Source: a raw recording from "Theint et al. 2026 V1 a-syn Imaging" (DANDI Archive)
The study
Lewy body dementias involve alpha-synuclein aggregates in cortical neurons and impaired visual perception. The authors inject primary visual cortex (V1) of Thy1-jRGECO1a mice with alpha-synuclein pre-formed fibrils, which seed aggregates, or a control solution, and image the awake mice through a cranial window over the following months.

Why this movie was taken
It is one of many recordings, of spontaneous activity or during drifting gratings, from different mice and months. Here an awake, head-fixed mouse faces a black screen 1 month after injection; the file does not say which injection it got. jRGECO1a, a red calcium indicator, brightens in neurons and their processes when they fire; aggregates are not reported. Left: fluorescence in upper layers of V1. Right: same field, dF/F against each pixel's 30th percentile in this clip, black 0% to white +85%; its faint flickering grain is photon noise. Pixels 1.1 µm, each panel about 410 µm wide. Excerpt of 59.6 s from a longer recording (10 Hz, 4 raw frames averaged, 0.4 s per frame). Frames are rigidly aligned; motion in depth remains and bleaching is uncorrected. No stimulus times.

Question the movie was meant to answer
Which neurons and processes are active without patterned visual stimulation, how often, and are they active separately or together?

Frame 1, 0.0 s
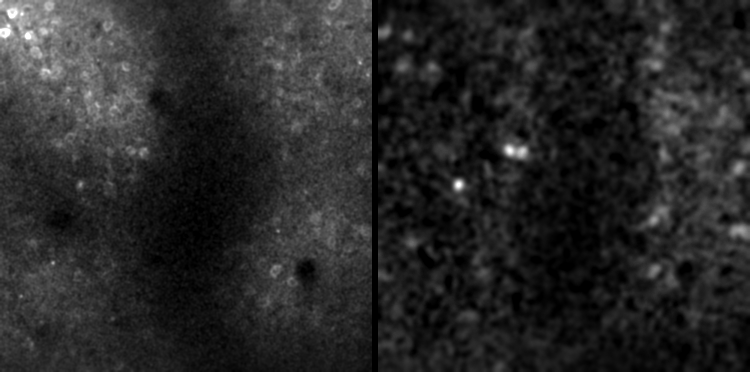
This is layer 2/3, most likely, of primary visual cortex in an awake mouse. The Thy1 promoter puts jRGECO1a mainly into excitatory pyramidal neurons. Their cell bodies appear as small rings because the indicator fills the cytoplasm and is largely kept out of the nucleus, while the haze between them is neuropil, the unresolved mesh of dendrites and axons. The broad dark band is probably the shadow of a large surface vessel that absorbs light, and the round dark holes are probably vessels diving into the cortex. When a neuron spikes, voltage-gated channels admit calcium and the indicator brightens within tens of milliseconds. In anaesthetised Thy1-jRGECO1a mice its signal halves in only 0.11 to 0.18 s (PMC6181368), so a brief burst here should fill little more than one 0.4 s frame, and longer signals imply continued spiking. With only a black screen in view, recurrent circuits, long-range inputs and arousal should drive most firing, and the recording asks whether cells fire alone or together.

The network is already sparsely active. Two adjoining somata beside the vessel shadow and a third nearby stand well above baseline, while most ringed cells stay near theirs. Neuropil is raised everywhere, by up to about 15% across the vessel and 8 to 10% on the other side, suggesting shared input, although a small shift in depth could also contribute. The brightest resting cells, clustered in one corner, show little dF/F, so their brightness probably reflects high expression or resting calcium rather than current firing.

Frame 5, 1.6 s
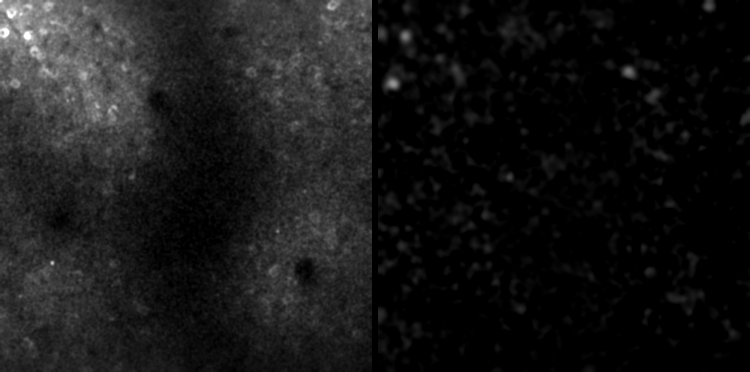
The network settles out of the first burst, and activity passes to different, scattered neurons. The three active somata beside the vessel shadow do not fade in step: at 0.4 s the one of the adjoining pair nearer the vessel is as strong as before, so it probably kept spiking, while its partner has lost more than half its signal. By 1.2 s all three are near baseline, as expected once spiking stops and pumps and exchangers clear the calcium. Neuropil across the vessel falls mostly within 0.8 s, consistent with a brief shared input ending. By 1.6 s most of the field is slightly below baseline. The vessel shadow falls by a similar fraction, probably because its faint light comes from the same active tissue, dimmed by the vessel.

Against this quiet background, a soma below the bright corner cluster climbs gradually from 0.8 s, one at the opposite corner is raised from 1.2 s, and another across the vessel appears only at 1.6 s. These staggered, distant onsets suggest largely separate firing. One high-resting corner cell also rises modestly, so bright resting cells are not all silent.

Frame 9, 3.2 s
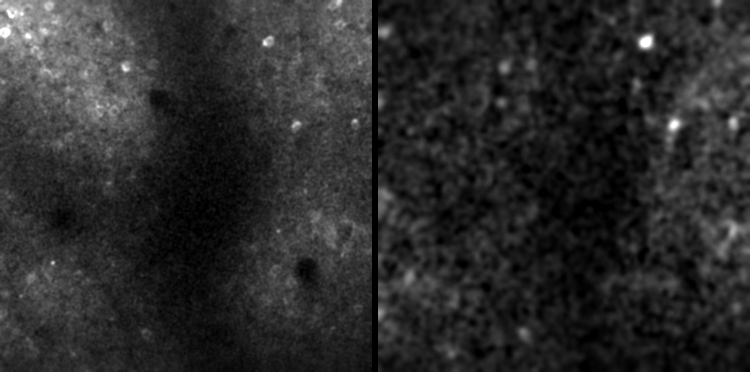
The network moves from single-cell firing to a broader, shared rise in activity. At 2.0 s a soma at the field edge, far below the bright corner cluster, jumps well above baseline together with a weaker neighbour. The neighbour fades by 2.4 s, while the edge cell stays strong through 2.8 s. That outlasts the indicator's decay, so the cell probably spiked repeatedly. A high-resting corner cell joins at 2.4 s, peaks around 2.8 s and is declining by 3.2 s, so strong resting brightness clearly does not mean silence.

Across the vessel, one soma starts rising at 2.8 s and is strongly active at 3.2 s, when two more join. The middle one has a short tail, probably a dendrite. Neuropil lifts across the field in that same 0.4 s, by 16 to 17% in most of that side and 10 to 14% elsewhere. The vessel shadow rises by about 10%, as much as the tissue around the corner cluster; it looks quieter only because dim areas are damped in the dF/F picture. A rise this widespread, together with sharply active somata, probably reflects synchronous input, perhaps with arousal.

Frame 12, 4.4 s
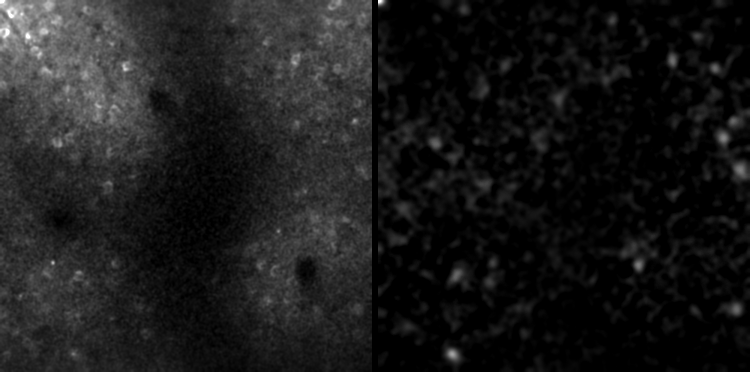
The network passes its activity to a new, larger set of neurons, then quiets. Across the vessel, the first soma dims sharply by 3.6 s and the middle one fades to about the level of its tail. That tail now shows as a process several tens of micrometres long, supporting the earlier reading of a dendrite. It stands out partly because the surrounding neuropil has fallen. The third soma, already rising at 3.2 s, strengthens by 3.6 s and stays strong at 4.0 s, so these cells overlap without being in step.

At 4.0 s neuropil lifts again by about 10 to 17% on both sides, and some 20 somata are active within the same frame, including one adjoining the third cell and others beside the bright corner cluster. This is the most cell-rich event so far, probably a shared drive recruiting a different subset. By 4.4 s neuropil has dropped to baseline and most of these cells are fading, while a few scattered somata, including one at the far lower edge, stand out.

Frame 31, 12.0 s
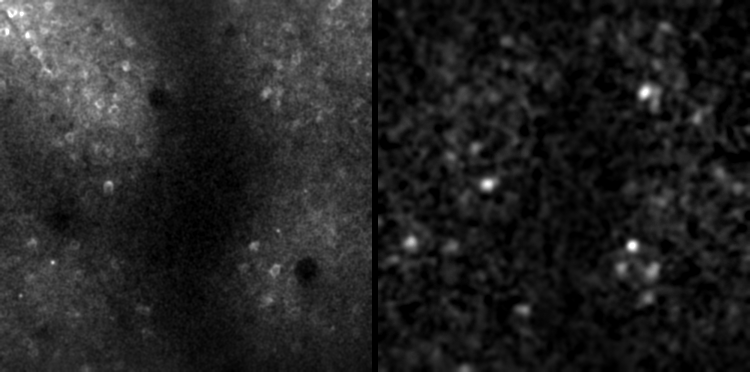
The network alternates between near silence and brief shared recruitment of partly different ensembles. Neuropil rises by about 6 to 11% at 4.8 s with few strong somata, and less at 5.6 s. At 7.6 s a soma beside the corner cluster and two adjoining cells at the far corner fire strongly with little neuropil rise; by 8.0 s almost no soma stands out. The field-edge cell of 3.6 s then fires alone across the vessel at 8.4 and 8.8 s and stays raised to 9.6 s, far longer than the indicator's decay, so it probably spiked repeatedly. At 9.6 s neuropil is up by about 10% on both sides, with some 14 active somata beside the corner cluster and across the vessel. By 10.4 s these are quiet and one soma between the cluster and the vessel shadow fires strongly, fading at 10.8 s against neuropil below baseline, so solitary firing also occurs without a shared rise.

At 12.0 s neuropil is up again by 6 to 9% with about 18 active somata, mostly new, including a group of neighbours beside the diving vessel. One of that group was also strongly active at 9.6 s, so membership overlaps. Recurrent drive or brief arousal changes probably gate these events.

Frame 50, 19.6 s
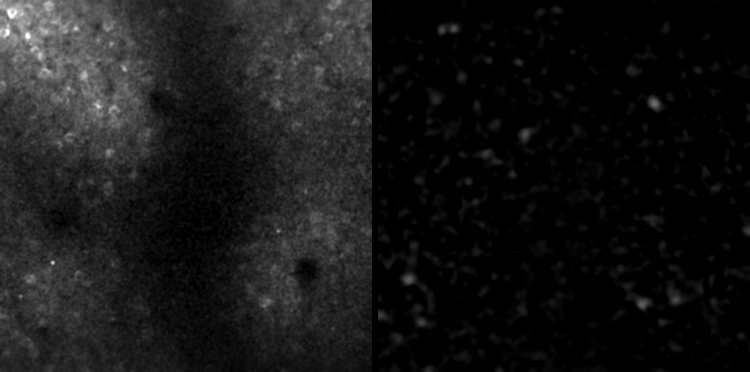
The network drops out of the shared event after 12.4 s, passes through smaller rises and sparse firing, then produces its largest event so far. During the lulls, one soma near the vessel shadow is active at 12.8 and 13.2 s and again at 14.4 s, when a different cell beside the bright corner cluster fires strongly. Neuropil lifts by 7 to 10% at 15.6 s, when that cluster cell fires again, and by a similar amount at 17.6 s. From 17.6 s one cell across the vessel stays strongly active for about 1.6 s, which implies sustained or repeated spiking.

At 18.4 s neuropil rises most toward the corner cluster and the far corner opposite. At 18.8 s it jumps by 13 to 19% everywhere, including the vessel shadow, and about 30 somata are active on both sides. A common drive therefore probably reaches many processes at once and now brings many cells to threshold, not just a few. By 19.2 s both signals have roughly halved, and by 19.6 s neuropil is below baseline. The cell near the vessel shadow is quiet at 18.8 s and rises only as the event ends, so it may follow its own inputs.

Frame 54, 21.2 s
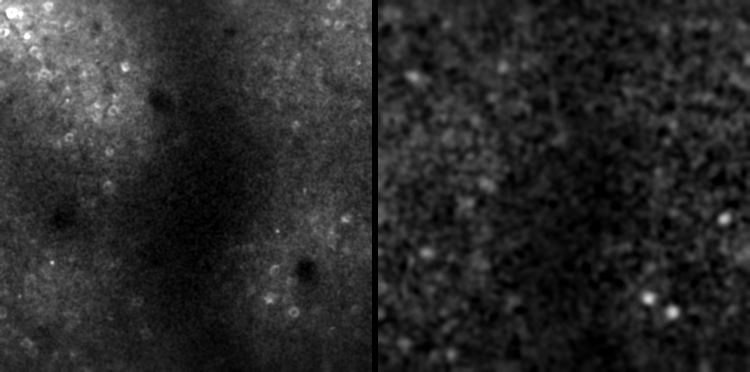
The network falls almost silent, then is recruited again within one 0.4 s frame. At 20.0 and 20.4 s neuropil is 6 to 12% below baseline everywhere, with only faint traces near the far lower edge and, at 20.4 s, beside the bright corner cluster. Every region falls by a similar fraction, consistent with a shared lull in synaptic and spiking activity after the large event.

Across the vessel, two neighbours begin to rise at 20.8 s. By 21.2 s one has faded into the background while the other is strongly active, joined by two somata below the diving vessel and one near the corner cluster. Neuropil rises by 10 to 17% on both sides in that frame, so a widespread input, perhaps recurrent or arousal-related, probably again pushes only a few cells to fire strongly. The ring beside the diving vessel is also modestly brighter at 20.8 and 21.2 s than at rest, a weaker response than that of its neighbours below.

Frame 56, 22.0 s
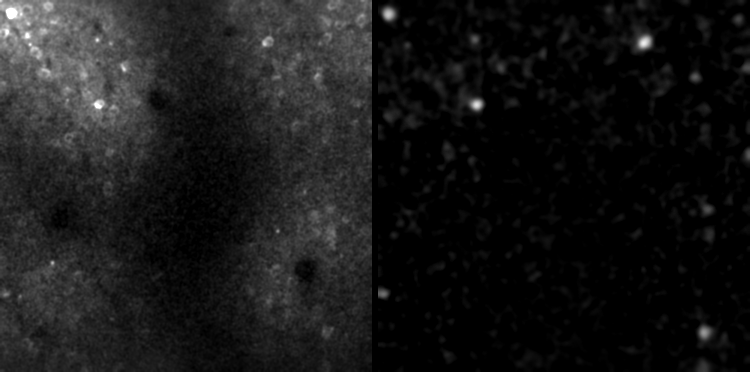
The network leaves the shared event within 0.4 s, and activity passes to a few scattered neurons while the neuropil goes quiet. At 21.6 s one soma below the bright corner cluster becomes strongly active and stays so at 22.0 s, suggesting sustained or repeated spiking. Its neighbour, already weakly raised at 21.2 s, peaks at 21.6 s and is almost gone 0.4 s later, so even nearby cells keep separate time courses.

At 22.0 s a soma across the vessel, the brightest corner cell and a cell below the diving vessel are also active, although neuropil has fallen to or slightly below baseline on both sides. Several neurons can therefore be active together without a visible neuropil rise, probably through private or sparse recurrent inputs.

The strongest somata of 21.2 s drop to weak traces by 21.6 s. That is fast but expected for this indicator, whose signal halves within about 0.2 s in anaesthetised mice of this kind (PMC6181368), so these cells probably fired one brief burst each.

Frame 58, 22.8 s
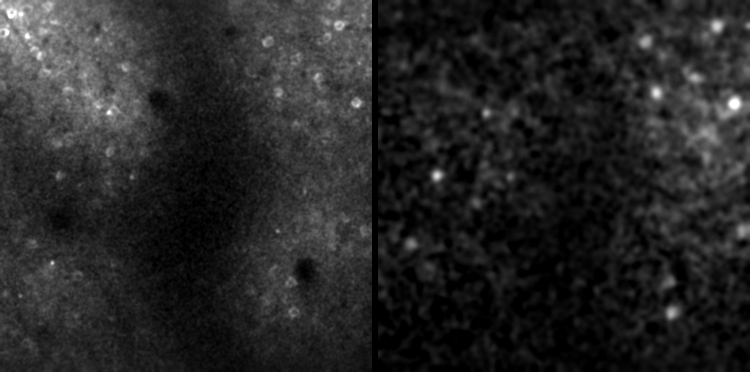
The network is recruited again after a one-frame lull, and this time the shared rise is lopsided. By 22.4 s most cells active at 22.0 s have dropped out, and only the soma across the vessel stands out strongly. At 22.8 s neuropil rises by about 17% in the upper and middle tissue across the vessel but only 4 to 7% on the corner-cluster side. Three somata there become strongly active; another fires below the corner cluster and one below the diving vessel. A regional input or local recurrent excitation probably adds to a wider drive.

The soma across the vessel that was active at 22.0 s fades only slowly, keeping about 60% of its signal at 22.8 s. That is too slow for clearance alone with this fast indicator, so it probably keeps spiking at a falling rate. The brightest corner cell loses most of its signal by 22.4 s and is near rest by 22.8 s, as after a short burst. It looked like a filled disc at 22.0 s largely because its ring exceeded the top of the display range.

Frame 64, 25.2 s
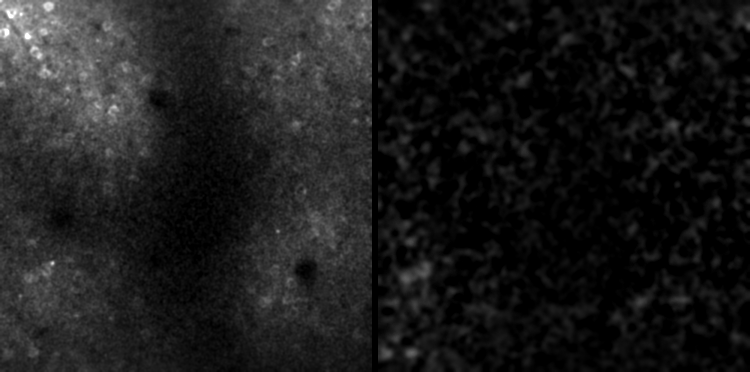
The network hands activity between small groups of neurons, then falls quiet. The lopsided event fades unevenly: one of its three strong somata across the vessel is gone by 23.2 s, the one at the field edge dims gradually, and two others flare. One of those two is the cell that had been fading since 22.0 s, so it fires again. Neuropil there stays raised until 23.6 s, supporting a local component.

At 24.0 s neuropil lifts again by 9 to 14% on both sides. The edge cell fires once more, now with an adjoining neighbour, another soma nearby and one beside the diving vessel. The neighbour stays strong at 24.4 s and fades by 24.8 s, so it probably fired longest; the last two drop to weak traces within one frame, as expected after a single brief burst.

A soma far below the corner cluster flares at 24.4 s and fades stepwise to a trace by 25.2 s. At 24.8 s neuropil rises again by 7 to 13%, nearly as much as at 24.0 s, but no new soma responds strongly, so this input probably stayed below threshold in most visible cells. By 25.2 s almost no cell stands out.

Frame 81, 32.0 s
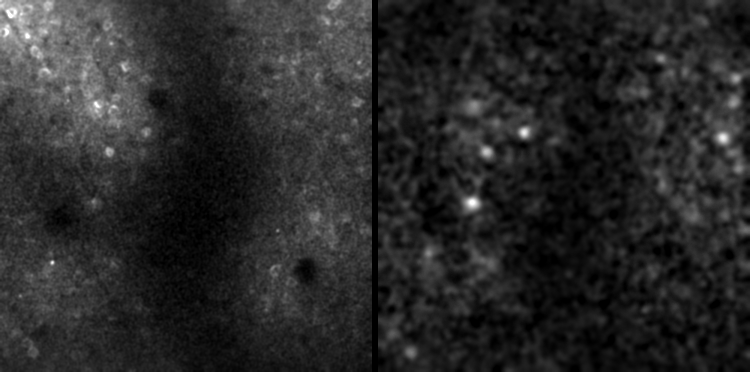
The network drops into a deep trough, recovers into sparse firing, and then joins in a shared event across both sides. At 26.4 s signal falls 9 to 14% below baseline in every part of the field, the vessel shadow included, and is back above baseline 0.4 s later. Ringed somata remain in view. This probably marks a brief, network-wide pause in activity, although a single frame cannot fully exclude brain motion or reduced light.

Two somata below the cluster are active between 26.8 and 27.6 s. A cell across the vessel fires at 28.0 s against another neuropil dip, and a cell beside the vessel shadow flares at 28.8 s but is gone by 29.6 s. Another soma below the cluster is faintly raised from 28.4 s, strongest at 29.6 s and still raised at 30.8 and 32.0 s, far outlasting one calcium transient and so suggesting repeated bursts. Several neighbours join it at 30.8 s with little widespread neuropil rise, consistent with local recurrent or shared input.

At 32.0 s neuropil lifts by 9 to 16%, most toward the far edge across the vessel, where several somata activate alongside others below the cluster. This patchiness suggests regional input on a shared drive.

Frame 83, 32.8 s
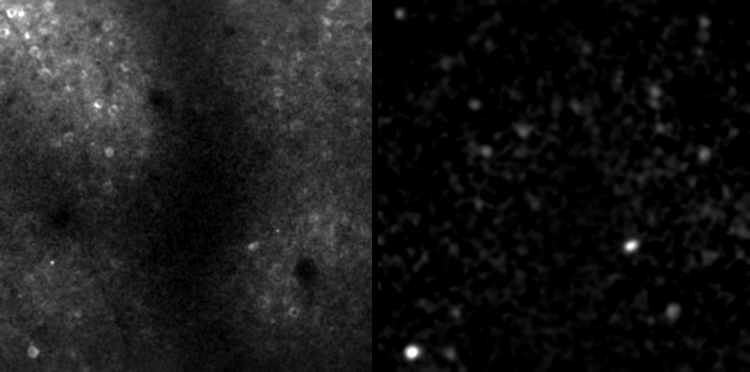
The network leaves the shared event within 0.4 s, and firing passes to a few widely separated neurons while the neuropil falls quiet. The strongest soma at the far edge across the vessel is almost gone by 32.4 s, and the strongest one below the corner cluster is gone by 32.8 s. The long-active soma nearer the cluster only dims over those 0.8 s, so it is probably still spiking at a lower rate.

A cell across the vessel, beside its shadow, begins rising at 32.4 s and is strongly active at 32.8 s, when a soma at the far lower edge jumps too. Neuropil is then at or below baseline nearly everywhere, so private or sparse recurrent input probably drives them. The lower-edge cell is not the one that stood out at 4.4 s, which lies about 40 µm away, so several neurons along that edge can fire during lulls.

The ring beside the diving vessel has faded back to its resting brightness, while a soma below it is weakly active, another small hand-over between neighbouring cells.

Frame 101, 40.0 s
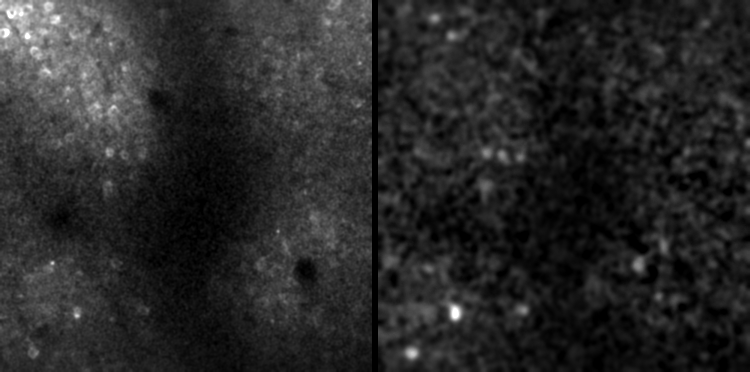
The network keeps rotating its activity through small, changing groups, while neuropil rises and falls in shallow waves. By 34.0 s both strong cells of 32.8 s have quieted and other somata are active on both sides. At 35.2 s neuropil jumps by 9 to 15% around the corner cluster and across most of the far side, but hardly at all toward the far lower edge, so this drive is regional. Several cluster cells and two somata beside the diving vessel fire in that frame. A soma below the cluster, active at 34.0 s, fires again and is strongest at 35.6 s. Neuropil stays 5 to 10% up through much of the next two seconds, with a field-edge cell across the vessel active from 35.6 to 36.8 s.

A soma near the vessel shadow is active from 34.0 to 34.8 s, absent at 35.2 s, then up again at 36.4 and 37.6 s when neuropil is only slightly raised, suggesting repeated bursts from its own inputs. At 38.8 s a cell below the corner cluster flares most strongly; its ring remains at 40.0 s without the signal, as expected after a burst.

At 40.0 s neuropil is up by 8 to 14%. Three neighbours in a row are modestly raised, probably sharing input, and a soma above the far lower edge fires strongly. The lower-edge cell of 32.8 s is active too, so it can fire with or without a neuropil rise.

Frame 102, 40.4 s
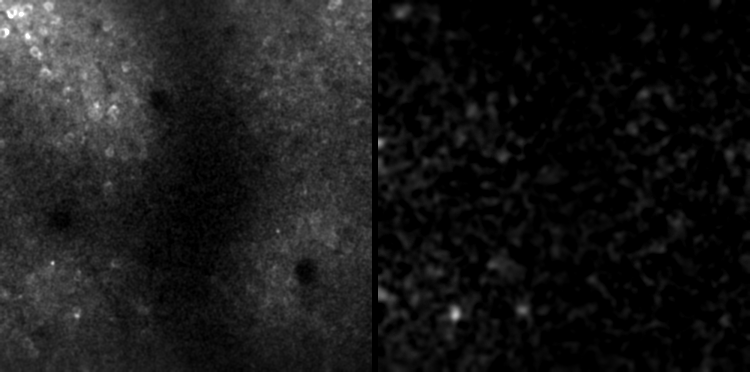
The network drops out of the shared event within 0.4 s: neuropil falls to near baseline on both sides, and only a few somata stay active. The soma above the far lower edge dims but remains the strongest, as expected if its burst is ending and pumps are clearing calcium. The weaker cell to its side, toward the vessel shadow, holds nearly steady, which with this fast indicator means it is probably still spiking. The three neighbours in a row lose most of their signal together, with only a trace left in the middle one, which fits a brief shared input ending.

The lower-edge cell and a soma beside the diving vessel also fall back almost to their faint resting rings. Signals this brief are what one short burst should give, so the fall probably marks a real, nearly simultaneous stop in firing across the field.

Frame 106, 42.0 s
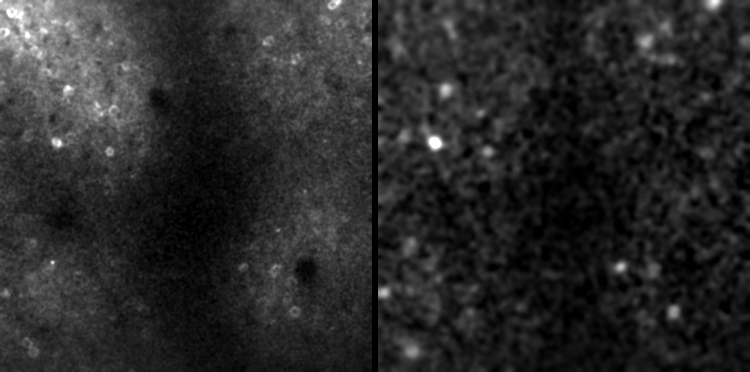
The network climbs out of the trough and relays activity through many scattered somata, without one sharp event. At 40.8 s neuropil recovers by about 8 to 11% on both sides, the vessel shadow included, as a field-wide return of activity should. A field-edge cell and a ringed cell below the corner cluster are strongest then. The ringed cell stays raised at 41.2 s, and by 41.6 s its ring remains without the signal, as after a brief burst.

A soma farther below the cluster climbs from a trace at 40.8 s to the strongest signal at 42.0 s, suggesting sustained or repeated spiking that adds calcium faster than it is cleared. A cell at the far corner across the vessel runs its own course, strong at 41.2 s, peaking around 41.6 s and dimmer by 42.0 s. Neuropil is lopsided too, raised mainly at the level of the corner cluster on both sides at 41.2 s and everywhere by 42.0 s. About 12 to 16 somata are active in each frame, so the overlapping but staggered timing suggests cell-specific inputs on a lasting shared excitation. Somata near the diving vessel join from 41.6 s.

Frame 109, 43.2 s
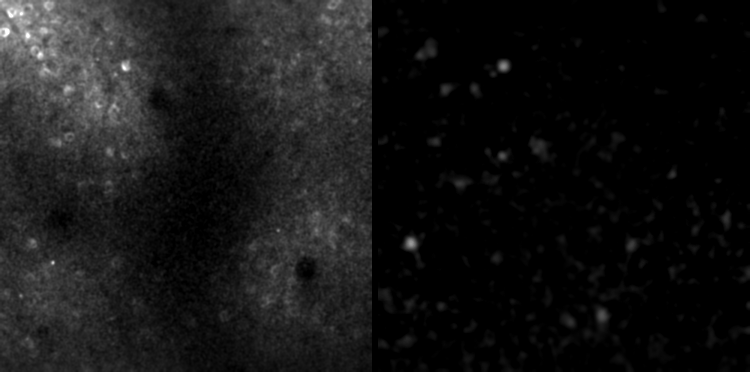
The network winds down from its scattered activity, leaving two widely separated neurons active against a field-wide trough. The strongest soma below the corner cluster loses most of its signal by 42.4 s, then lingers before fading by 43.2 s, so some spiking probably followed its main burst before pumps cleared the calcium. The far-corner activity across the vessel is gone by 43.2 s. Near the far lower edge, activity moves between close neighbours at 42.4 and 42.8 s before it too disappears.

A soma between the cluster and the vessel shadow rises from a trace at 42.8 s, and another toward the field edge strengthens at the same time. At 43.2 s they are about equally strong, probably through separate inputs since the neuropil around both is quiet.

At 43.2 s signal falls 2 to 7% below baseline everywhere, the vessel shadow included. This is shallower than the trough of 26.4 s and probably reflects a shared pause in activity, since the two late cells rise against it.

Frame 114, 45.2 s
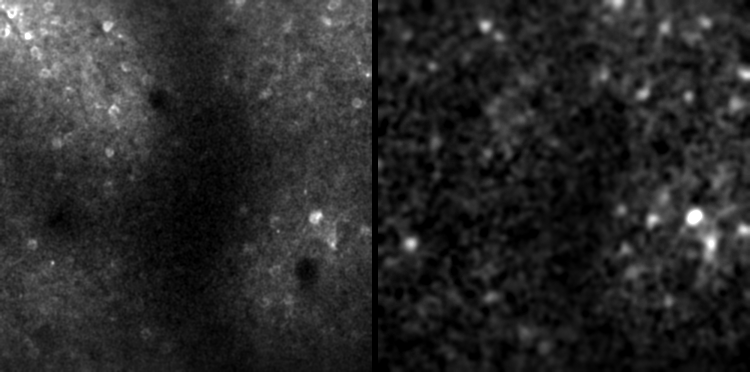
The network stays nearly silent, then recruits scattered cells one after another before a broad shared event at 45.2 s. At 44.0 s neuropil lifts slightly, and a soma above the diving vessel activates. By 44.4 s neuropil is low again, yet three somata in and below the corner cluster fire with one at the far edge across the vessel. The strongest keeps its ring as its signal fades, as expected for spiking and calcium clearance.

The soma above the diving vessel dims at 44.4 s, returns at 44.8 s and peaks at 45.2 s, suggesting repeated bursts. By then neuropil rises on both sides, by 11 to 18% across the vessel and 7 to 8% on the other, and more than 20 somata are active. Several lie around the repeatedly firing cell, with an elongated, probably dendritic, signal beside it. That patchiness suggests regional input or local recurrence on a wider drive.

The field-edge cell of 43.2 s falls to a trace at 43.6 s, as a different soma some 60 µm away flares, and fires again at 45.2 s. Both time courses fit short bursts reported by a fast indicator.

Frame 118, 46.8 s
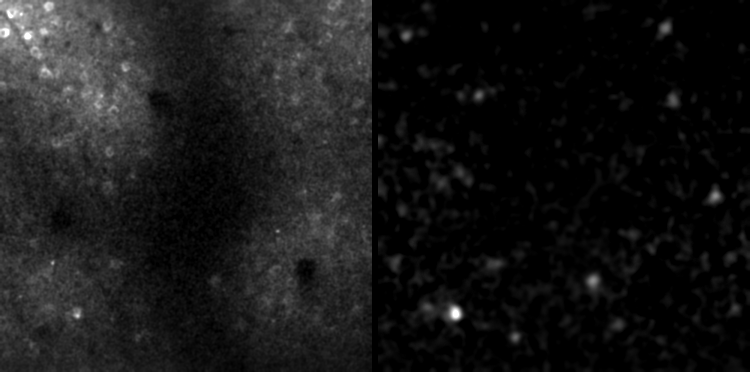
The network hands activity from across the vessel to the corner-cluster side, then falls quiet. The soma above the diving vessel fades from 45.2 s and is down to about a quarter by 46.0 s, a little slower than clearance alone should be, so its spiking probably tailed off. The elongated signal beside it fades faster; if it is a dendrite, its high surface-to-volume ratio could speed clearance.

At 46.0 s neuropil rises again by 8 to 14%, as large as the event at 45.2 s but now strongest on the corner-cluster side. The strongest cells are one in the corner cluster and two beside or below it. One of these was already active at 45.2 s, so it probably fired again. All three dim by 46.4 s while their rings remain, supporting brief spiking on shared input, as a neighbour nearer the vessel shadow joins late.

By 46.8 s neuropil is back near baseline across the field. A soma near the far lower edge nevertheless climbs from weak activity at 46.4 s to the strongest signal, probably through private input.

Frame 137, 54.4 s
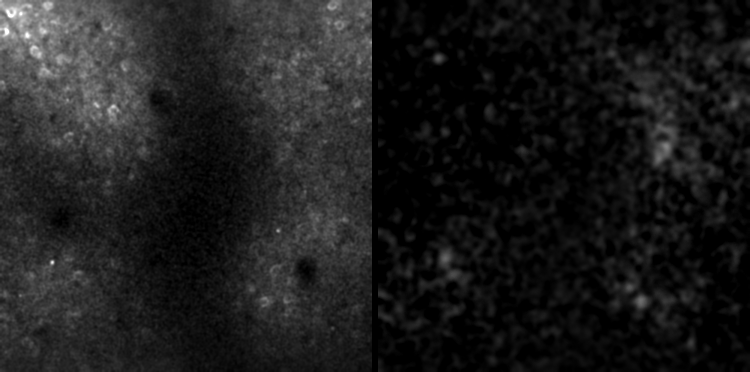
The network moves through a lull of isolated firing into a run of shared rises, then quiets and ends in a local, mostly diffuse response. The strong soma of 46.8 s is quiet by 48.0 s. A cell beside the diving vessel fires strongly at 47.6 s and one below the corner cluster at 48.8 s, each nearly alone. At 48.0 s neuropil is raised only toward the far lower edge on the cluster side, by about 8%. Neuropil then rises on both sides at 49.6, 50.4 and 51.2 s. At 50.4 s it is strongest, about 16%, in the far upper corner across the vessel, where somata activate along with others in the corner cluster and near the far lower edge. By 52.0 s the raised neuropil, 5 to 10%, is mainly on the cluster side. The balance between sides thus shifts from rise to rise, suggesting regional drives added to a common one.

Two cells fire strongly against a quiet field, one in the cluster from 52.8 s and one at the field edge peaking at 53.2 s; both then fade. The cluster cell turns from a filled disc to a ring largely because it fell back within the display range. At 54.4 s an irregular patch across the vessel, larger than a soma and without a clear ring, rises for one frame, probably dendrites and axons receiving local input, although an out-of-focus neuron could contribute.

